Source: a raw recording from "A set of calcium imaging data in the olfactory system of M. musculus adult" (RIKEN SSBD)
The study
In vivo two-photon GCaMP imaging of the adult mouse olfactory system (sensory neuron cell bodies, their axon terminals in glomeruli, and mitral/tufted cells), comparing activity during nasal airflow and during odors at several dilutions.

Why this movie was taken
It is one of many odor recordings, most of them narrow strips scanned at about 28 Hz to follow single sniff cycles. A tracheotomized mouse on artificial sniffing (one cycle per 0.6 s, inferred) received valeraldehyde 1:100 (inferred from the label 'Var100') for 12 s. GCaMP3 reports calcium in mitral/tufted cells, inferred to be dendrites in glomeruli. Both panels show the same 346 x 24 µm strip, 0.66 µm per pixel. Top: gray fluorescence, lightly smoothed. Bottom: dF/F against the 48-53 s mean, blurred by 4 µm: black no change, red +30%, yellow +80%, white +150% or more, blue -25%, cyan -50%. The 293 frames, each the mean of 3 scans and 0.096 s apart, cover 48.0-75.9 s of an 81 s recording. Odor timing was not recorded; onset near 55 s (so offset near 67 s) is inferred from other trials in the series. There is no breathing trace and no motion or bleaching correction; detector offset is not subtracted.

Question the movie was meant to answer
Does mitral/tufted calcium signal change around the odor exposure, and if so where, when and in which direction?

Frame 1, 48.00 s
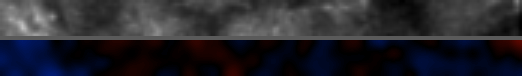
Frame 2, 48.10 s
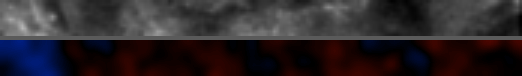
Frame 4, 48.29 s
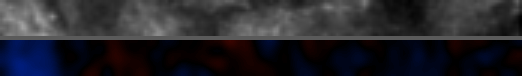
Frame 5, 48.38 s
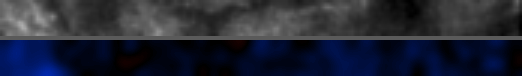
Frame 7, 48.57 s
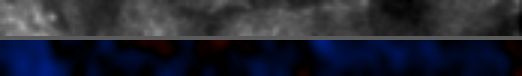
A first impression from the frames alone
Odor reorders sniff timing: the far stretch joins the end tuft while the middle lags almost to antiphase. Before odor, the far stretch and middle both follow the end tuft by about 0.1-0.15 s (notes). During odor, the end tuft and far stretch are high together while the middle is dark (59.94, 62.33, 62.91, 64.72 s). The middle is as high as or higher than the end tuft when the end tuft is low (61.47, 63.86, 66.25 s). Known: stronger drive can advance mitral/tufted firing within a sniff. Inference: odor turns a near-common ripple into two alternating groups, through input strength or lateral inhibition. A shift that differs between regions cannot come from one brightness or motion signal, but a rise that lasts longer under slow GCaMP3 could mimic part of the lag.

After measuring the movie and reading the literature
Odor splits a shared sniff rhythm by region
Before the odor, the middle and far parts of the imaged strip of mouse olfactory bulb brighten together once per sniff; in four of four trials of one field the odor separates them by about a quarter to a third of a sniff, a timing shift of the kind the likely source study is cited for.

Tests that would settle the cause could not be run: no sensory-terminal recording, no block of inhibition, no blank or other odor, no other field. What follows rests on four repeat trials of one field.

Seen. Before odor, the middle tufts and the far stretch share one sniff phase (differences -4 to +24 ms); the end tuft leads them by 109-178 ms, a noisy figure because its rhythm is weak. During valeraldehyde, middle A falls 185-195 ms and middle B 155-161 ms behind the far stretch, in 4 of 4 trials, every interval excluding zero. All 24 middle bins lag far by more than 100 ms during odor and none before, in each movie. Afterward the split mostly closes (5-48 ms).

The reader's wording is too strong in two ways. The middle trails the end tuft by 171-216 ms, about a third of a cycle, not half. And most of the change is the far stretch moving about 125 ms earlier on the sniff clock in this movie, while the middle moves only 20-60 ms later. The middle's added lag behind the end tuft is significant in only 3 of 4 trials.

Averaging three scans does not create it: simulated lags return within 2 ms. Image motion at the sniff rate is at most 0.023 pixel. Scattered light would make the regions more alike.

Cause, inferred. The delay is already present on the first odor sniff in 4 of 4 trials (middle half-rise 120-154 ms behind the end tuft, far 42-60 ms), so region-specific response latency explains it more simply than groups set alternating by inhibition. The middle's troughs never fall below those before or after odor, though phasic inhibition could still shape timing. Input strength is only partly supported: stronger regions lag less across the strip, but not consistently within the middle, and the far stretch moves slightly earlier, not later, as it weakens. Calcium kinetics may supply part of middle B's lag. Whether the delay starts in the nose or the bulb is untested.

Known. PMC8059884, opened in part, finds glomerulus- and odor-specific latencies already in the input to mitral/tufted dendrites. The likely source, Iwata and colleagues 2017, could not be opened; PMC12506969 describes it as reporting odor-caused phase shifts of an airflow-driven mitral/tufted rhythm. The file label suggests its Figure 5 or S5 (inference). Only this field's lag values remain as new.

Verdict: a repeatable odor-evoked phase split; antiphase is overstated and alternation by inhibition is unsupported.

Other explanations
Lateral or feedforward inhibition as main cause: about 15%. For: subtracting the pre-odor rhythm leaves a small middle component roughly 215-280 ms behind the corresponding end component, nearer antiphase than the raw lag; this assumes the pre-odor rhythm is unchanged under odor, untested. Against: full delay on the first sniff; troughs of the middle (10th percentile +5 to +13%) stay above pre- and post-odor ones, though phasic inhibition on top of excitation need not go below baseline. The needed test, blocking inhibition, cannot be run.
Slow indicator or longer-lasting rise: below 10% as sole cause. Zero-delay low-pass of the end trace fits middle A at R2 0.68-0.77, with delay 0.82-0.90. Against this dismissal: for middle B zero delay does nearly as well (0.83-0.89 versus 0.89-0.94), and with far as source 0.86-0.91 versus 0.92-0.96, so kinetics may supply part of B's lag.
Same delay already in sensory terminals: about 50%, a version of the best explanation, untestable here.
Averaging of 3 scans: simulated; imposed lags of 0-200 ms return within 2 ms. The small blur mixes regions only at borders. Scattered light would pull the middle toward far's phase. Motion: at most 0.023 px sniff-locked. The excerpt cannot create phase. Together under 3%.

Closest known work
Nearest opened in part: PMC8059884: glutamate input to mitral/tufted dendrites has inhalation latencies specific to glomerulus and odor (range 127 ms in awake mice), matched by calcium in the same glomerulus, with sensory neurons named as a major source. Same: region-specific timing within the sniff. Differs: indicator, and no comparison with the pre-odor air rhythm of the same spot in the passages read.
Nearest in substance: Iwata et al. 2017 (not opened; known through PMC12506969, a check, and cited in PMC7378796): odor shifts mitral/tufted phase from an airflow-set rhythm. 
PMC7378796 (opened in part): sniff-locked calcium in bulb output cells; mitral cells use phase advance in excitatory responses; about cell types and brain state.
PMC6597857 (opened in part): artificial inhalation, diverse onset and peak times; one inhalation per 4 s.
PMC6397951 (abstract only): glomerulus-specific onset latencies in juxtaglomerular cells.
Left as new: only the lag values for this field; no new principle.

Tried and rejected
Motion: sub-pixel registration, at most 0.023 px at the sniff period (first attempt stopped on a code error). Repeated frames and saturation: none that matter. Sniff-period drift: far-stretch fits 1.661-1.673 Hz throughout; the far-middle comparison uses the same frames and needs no clock. Scan averaging: simulated, lag error below 2 ms. Low-pass kinetics alone: inadequate for middle A, not clearly so for middle B. Below-baseline suppression: not seen. Simple strength-to-latency rule: mixed, fails within the odor period and within the middle. Rise timing at the full 28 Hz, blank trials and sensory terminals: not available.

